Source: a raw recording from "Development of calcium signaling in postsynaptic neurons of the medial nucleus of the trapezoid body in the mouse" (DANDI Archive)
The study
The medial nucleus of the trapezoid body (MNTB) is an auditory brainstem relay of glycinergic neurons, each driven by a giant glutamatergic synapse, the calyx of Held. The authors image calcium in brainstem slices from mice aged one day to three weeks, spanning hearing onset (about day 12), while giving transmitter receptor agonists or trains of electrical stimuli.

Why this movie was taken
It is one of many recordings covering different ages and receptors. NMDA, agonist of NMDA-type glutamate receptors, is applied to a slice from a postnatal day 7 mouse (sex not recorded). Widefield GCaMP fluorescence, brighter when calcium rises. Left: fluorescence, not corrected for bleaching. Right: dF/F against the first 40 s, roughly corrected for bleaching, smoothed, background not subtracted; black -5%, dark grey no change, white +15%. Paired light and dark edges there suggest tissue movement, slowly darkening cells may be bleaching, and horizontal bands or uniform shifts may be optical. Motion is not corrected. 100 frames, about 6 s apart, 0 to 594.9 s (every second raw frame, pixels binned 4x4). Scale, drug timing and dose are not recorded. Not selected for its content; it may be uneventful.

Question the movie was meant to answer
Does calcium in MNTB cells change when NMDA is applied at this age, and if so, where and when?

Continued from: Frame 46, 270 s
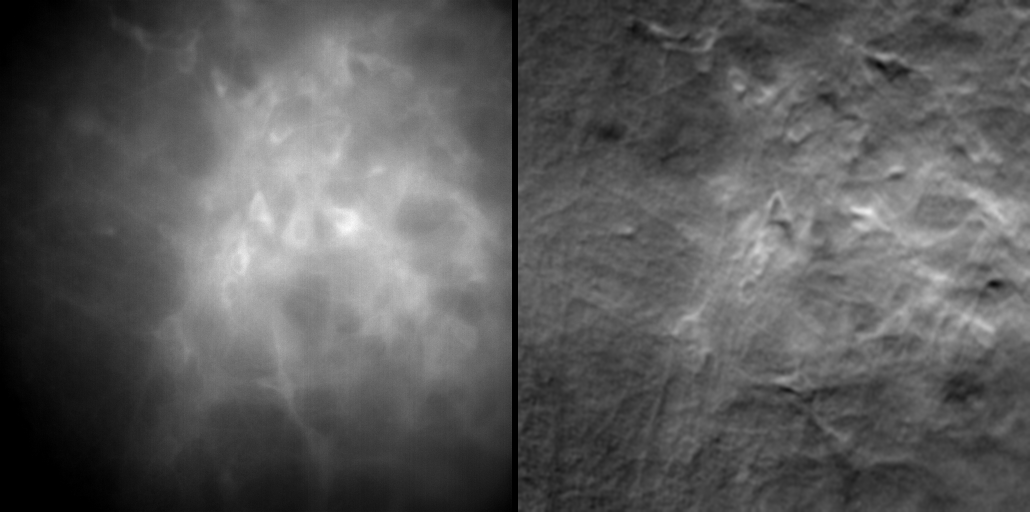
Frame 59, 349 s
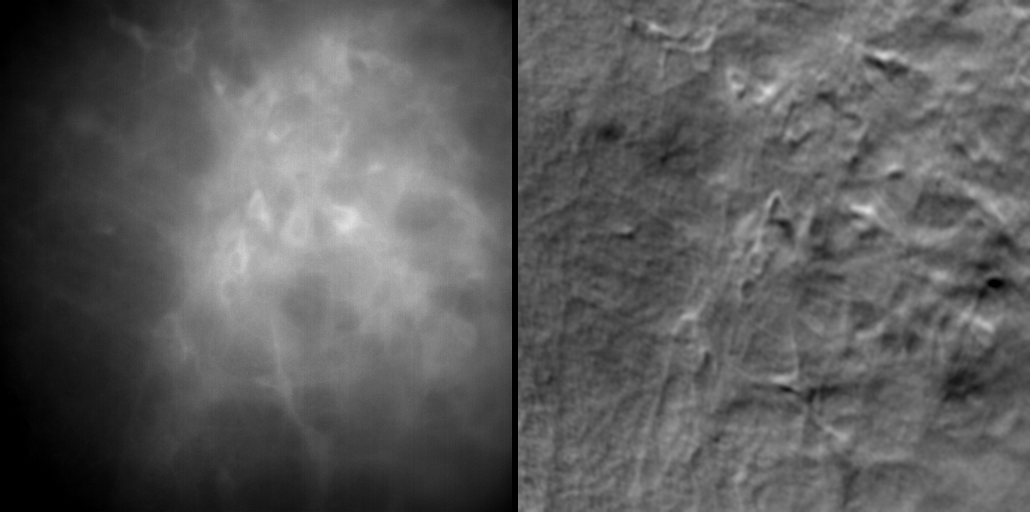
The MNTB tissue has now lost about two thirds of its peak calcium signal, so over these 79 s clearance has clearly outpaced any remaining entry through NMDA receptors. The central labelled tissue falls from about 5.6% to 3.0%, outside the optical bands, while the haze around the irregular process and the soft patches around the large oval fade progressively. Half of the peak gain is gone roughly 90-130 s after the crest. Pumps and exchangers are probably restoring resting calcium, but bleaching could contribute, since raw fluorescence also dims.

The compact patch that responded first is back at its starting contrast, whereas a body toward the right edge keeps more than half of its local gain even when the drift is followed, so it may still hold some calcium. Sharp relief along cell borders and the branching process increases, which points to continuing displacement.

Several small bodies below the oval, the compact spot near the right edge and an irregular dim patch below it keep darkening. Calcium falling below its starting level is possible, but bleaching or slow drift is at least as likely.

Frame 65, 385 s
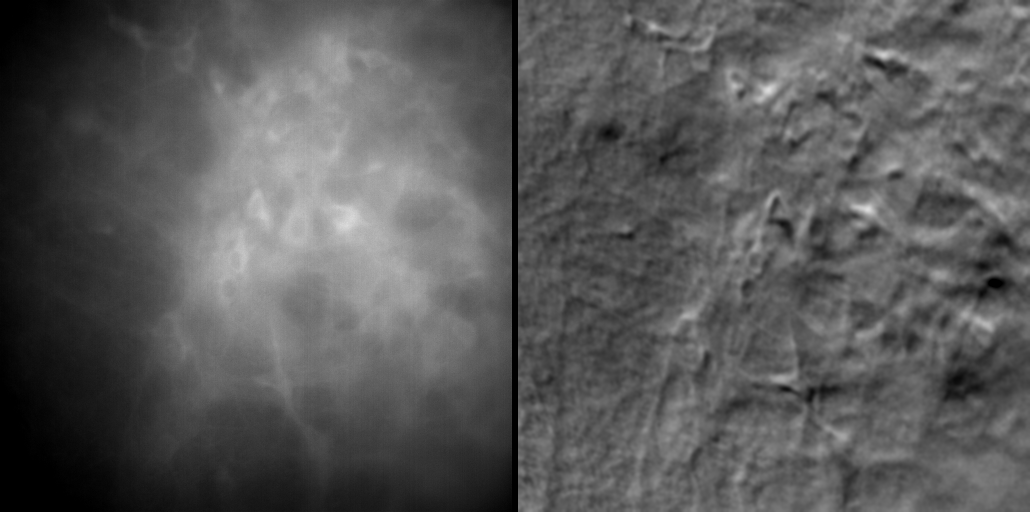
The MNTB cells continue a slow recovery: between 349 and 385 s no soma, process or patch of haze starts a new calcium rise, and the central labelled tissue fades only from about 3.0% to 2.4%. Roughly a quarter to a third of the peak gain is left, so calcium is probably approaching its starting level but has not clearly reached it. The rough bleaching correction leaves the exact level uncertain. No second wave of entry follows, so NMDA has either washed out or now drives too little net entry to detect.

The irregular process has lost its local gain once drift is followed. The body toward the right edge keeps its shape and contrast, and because that contrast appeared abruptly with the response and not with the earlier drift, a sustained calcium rise is at least as likely there as lasting displacement. The small dark bodies below the oval, the compact spot and the irregular dim patch change only slightly, with no sign of recovery, which fits bleaching or a position offset at least as well as lowered calcium.

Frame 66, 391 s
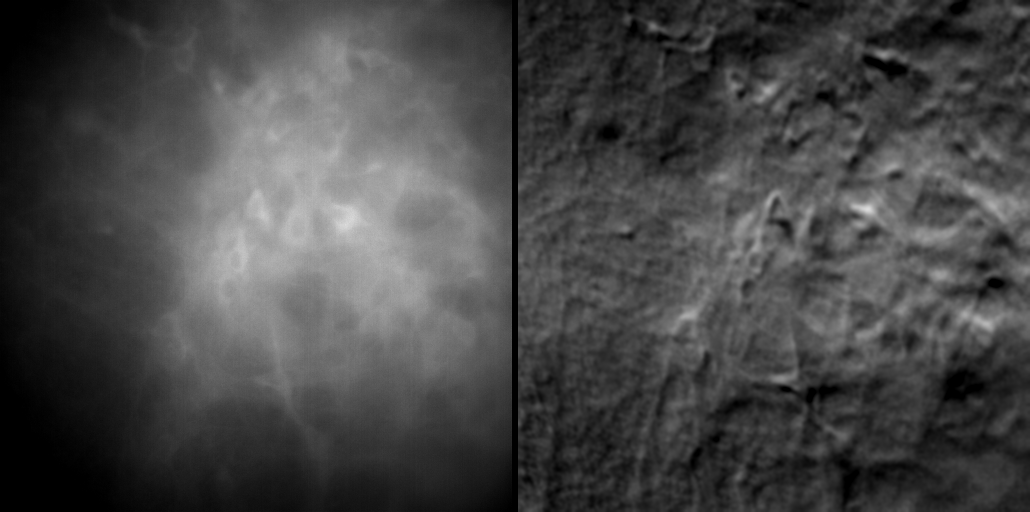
The MNTB cells show no new calcium rise or fall between 385 and 391 s. The irregular process, the bodies beside it, the patches around the large oval and those toward the right edge keep their shape and nearly the same local contrast, and the central labelled tissue stays level within about 0.1%, so no detectable imbalance between calcium entry and removal has opened up on this timescale.

The upper and lower strips darken by about 4-5% within 6 s, taking labelled neurons, the branching process, neuropil and poorly labelled side tissue down together. That is the optical banding again; pumps clearing calcium would not act on all of these at once.

The central labelled tissue now looks lighter than its surroundings, mainly because those surroundings dimmed, so it is not renewed NMDA-driven entry. The bands held nearly constant through the 180-198 s rise, so they do not explain that response.

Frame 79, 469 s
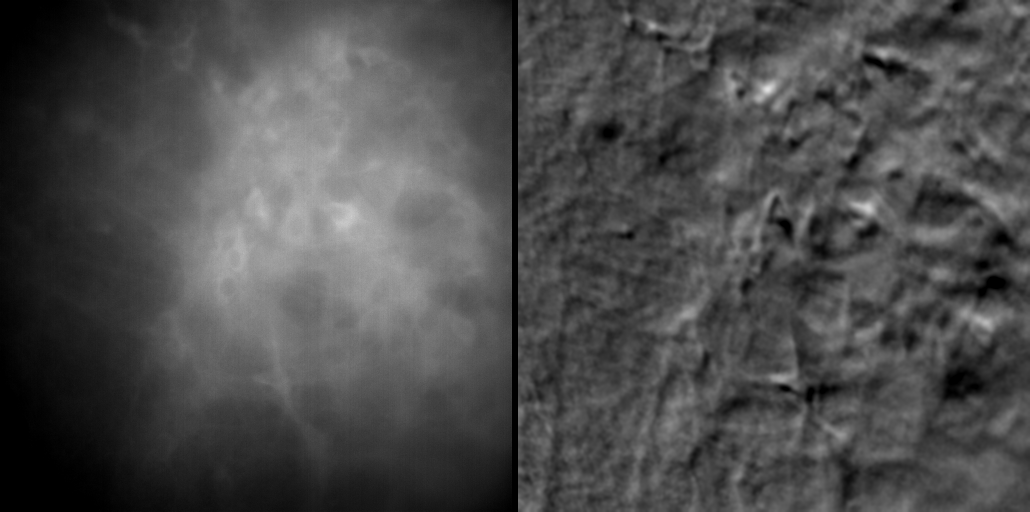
The MNTB cells start no new calcium rise between 391 and 469 s, and what is left of the diffuse central signal slowly fades, from about 2.4% to 0.8%. The haze around the irregular process and the large oval becomes nearly level with the poorly labelled side tissue by 469 s. Continued clearance fits, although bleaching of the brightest tissue could produce the same slow decline.

The small bodies along the irregular process now show darker interiors inside lighter rims, and in raw fluorescence they look like distinct rings, so the process is probably at least partly a string of small cell bodies. A GCaMP-poor nucleus inside labelled cytoplasm gives that look, and nucleus-excluded GCaMP is known in other neurons (PMC9699699). Slow focus drift bringing nuclei into view, with loss of overlying haze, explains the change better than calcium leaving their cytoplasm. The small dark bodies below the oval also deepen a little without recovering, again consistent with bleaching or drift.

The broad darkening and lightening at 403, 415, 445 and 457 s crosses all tissue and reverses within frames, so it remains optical. The body toward the right edge persists almost unchanged, so sustained calcium there remains possible.

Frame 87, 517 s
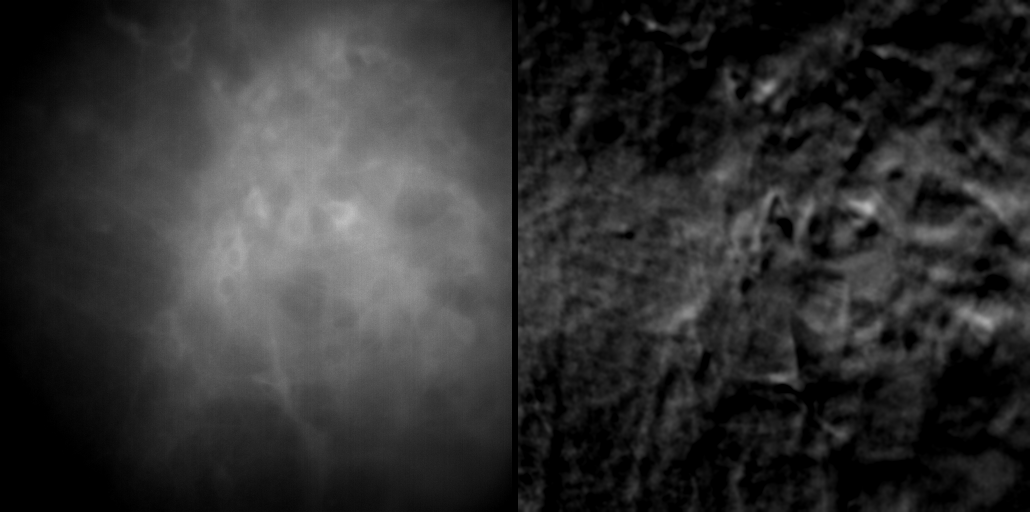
The MNTB cells start no new calcium rise from 469 to 517 s, and the large oval, the bodies along the irregular process and the patches toward the right edge keep almost the same local contrast. The slow fading continues at about its earlier pace: the central labelled tissue falls by roughly 1% from 469 to 511 s. The poorly labelled side tissue loses about two thirds as much, so bleaching or an optical decline probably makes up most of this, with only a small remainder left for calcium clearance. The lack of rebound fits NMDA having washed out or its receptors having desensitized, which this movie cannot separate.

At 517 s the upper and lower strips darken abruptly by about 5%, and the middle dims by less than 0.5%. Labelled cells and poorly labelled side tissue fall together while local contrast survives, so this is the optical banding again, not calcium extrusion or renewed activity in the centre.

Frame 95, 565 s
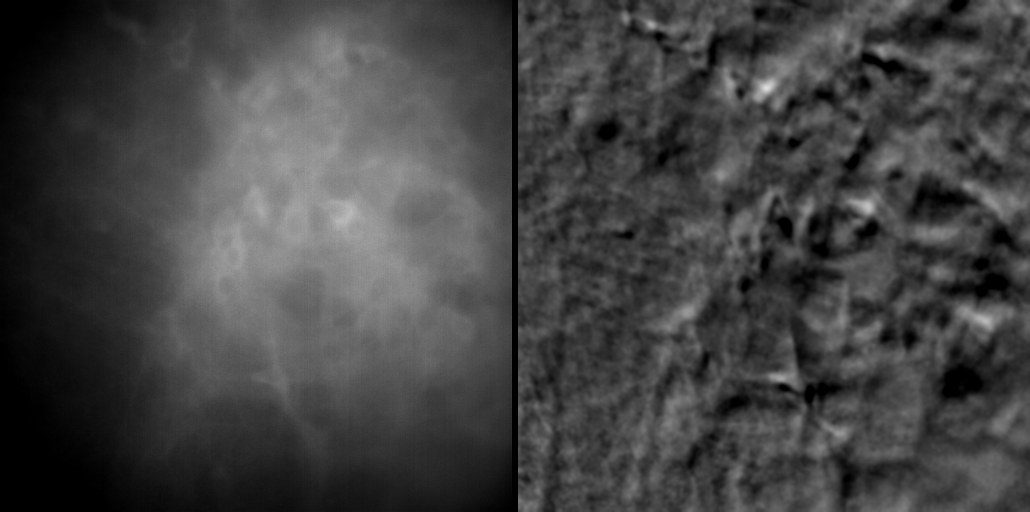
The MNTB cells show no new calcium event between 517 and 565 s. The bodies along the irregular process, the surroundings of the large oval and the patches toward the right edge keep nearly the same local contrast throughout, and the central tissue stays within about 0.5% of one level. Any calcium entry and removal therefore appear balanced, more than six minutes after the peak, with no sign of a second NMDA response or of slow oscillations in single cells.

The tissue toward the upper and lower edges lightens at 535 s, darkens again at 541-547 s and lightens by 559 s. Labelled cells and poorly labelled side tissue change together and return to earlier levels, so this is the optical banding, not calcium movement.

The irregular dim patch below the right-edge patches has the same outline each time the banding lifts. When the continuing drift is followed, it is no dimmer against its surroundings than at the start of the recording, so displacement explains it better than actively lowered calcium.

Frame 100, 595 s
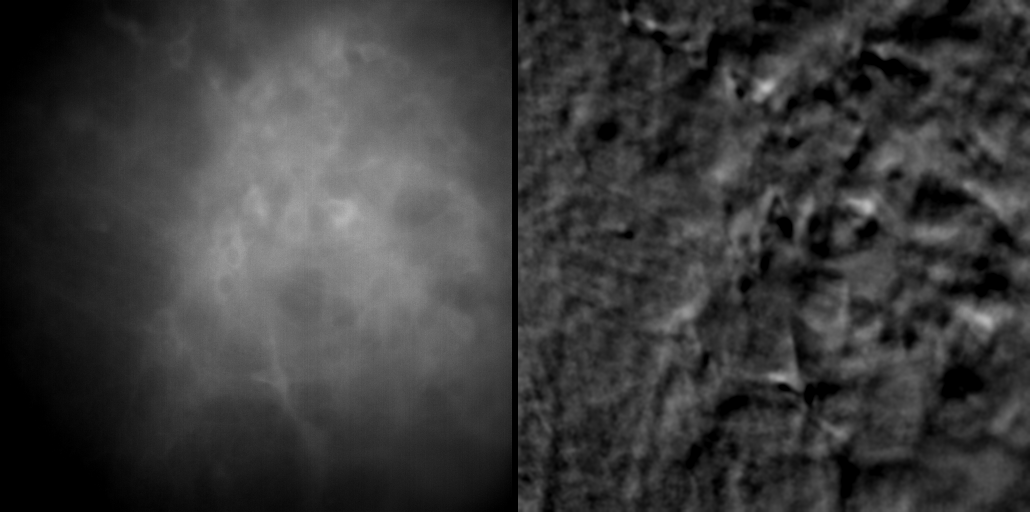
The MNTB cells end the recording without a second calcium event: from 565 to 595 s the bodies along the irregular process, the surroundings of the large oval and the patches toward the right edge keep their shape and local contrast. Calcium entry and removal therefore still look balanced. Tissue toward the upper and lower edges is lighter at 577-583 s and abruptly darker from 589 s, in labelled cells and poorly labelled side tissue alike, so this is again the optical banding.

Across the movie, the best evidence for an NMDA response at P7 is one calcium rise, starting at 174-180 s in scattered bodies and processes, reaching about 12% in the central labelled tissue at 198-204 s and clearing over minutes. NMDA receptor entry is the probable cause, but without drug timing, an antagonist or a control this remains an inference. Haze leaves the size of the response within single cells and the number of responding cells uncertain. The bleaching correction pins the last 40 s near zero, so a lasting regional rise cannot be excluded, and one body toward the right edge keeps a local gain to the end.

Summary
In the working MNTB, calyces of Held release glutamate onto principal neurons, which relay it as glycinergic inhibition. At P7, NMDA receptors can admit calcium once depolarization relieves magnesium block; voltage-gated channels may add more, while pumps and exchangers remove it.

Until about 168 s, the labelled tissue shows no calcium rise, only slow drift of the slice and optical bands that cross all tissue but spare the centre. Two soma-sized patches light up at 174 s, and filled bodies and an irregular process follow at 180 s. By 186-192 s the rise spreads through labelled cells, including one bright soma, and through the haze, about twice as much as in the poorly labelled side tissue. The central tissue crests at 198-204 s, about 12% above its level just before. Half of the gain is gone about 90-130 s later and two thirds by 349 s, with bleaching possibly contributing. No second rise follows by 595 s. The dark patches that deepen late fit drift or bleaching at least as well as lowered calcium.

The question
Largely yes. Calcium very probably rises once in labelled MNTB tissue. The best evidence is at 174-198 s: filled bodies, the irregular process and surrounding haze brighten in raw fluorescence too, and the change remains when drift is followed and lies outside the bands. Earlier frames (0 and 120 s) lack this pattern. The size is a lower bound, since background is not subtracted. Full recovery cannot be judged, because the bleaching correction pins the last 40 s near zero.

NMDA receptor entry is the probable cause, but drug timing and dose are not stored. Five other NMDA recordings of the dataset, from mice aged 7, 8 and 14 days, all begin to rise at about 145-180 s, which supports a drug applied on a common schedule. In one that also tests the blocker AP5, a second rise at about 20 minutes is much smaller than the first; its drug order is not stored, so it does not prove receptor dependence. No recording without agonist was compared. Responding cell types are unidentified, and haze leaves single-cell size and cell number uncertain.

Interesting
1. Responders switch on in sequence over about 24 s: two patches at 174 s, the irregular process and a body toward the right edge at 180 s, a bright soma and small bodies at 186 s, and one small body only at 198 s. Drug diffusion, uneven receptor density or differing relief of magnesium block could stagger onset. Confidence is high for the stagger, low for its cause. Local NMDA puffs, faster imaging and low magnesium would separate these, and tetrodotoxin could show whether spiking is needed.

2. The large oval and other rounded dim profiles brighten slightly less than the haze around them, as expected if they only pass on light from responders. They could be weakly expressing principal neurons or vessels, and some responders could be glia. Confidence is low. Cell-type markers with confocal or two-photon imaging would test this.

3. Cells recover unevenly. The first patch is back at its starting contrast by about 349 s and the irregular process by 385 s, but a body toward the right edge keeps about half its local gain to the end. Slow extrusion or continued entry could sustain calcium there; a focus change is the main alternative. Confidence is low to moderate. Z-stacks with a calcium-insensitive dye would decide. They would also test the bodies that look increasingly ring-like: GCaMP-poor nuclei coming into focus are likeliest, since the rings are faintly visible before the rise, and NMDA-induced swelling is much less supported.

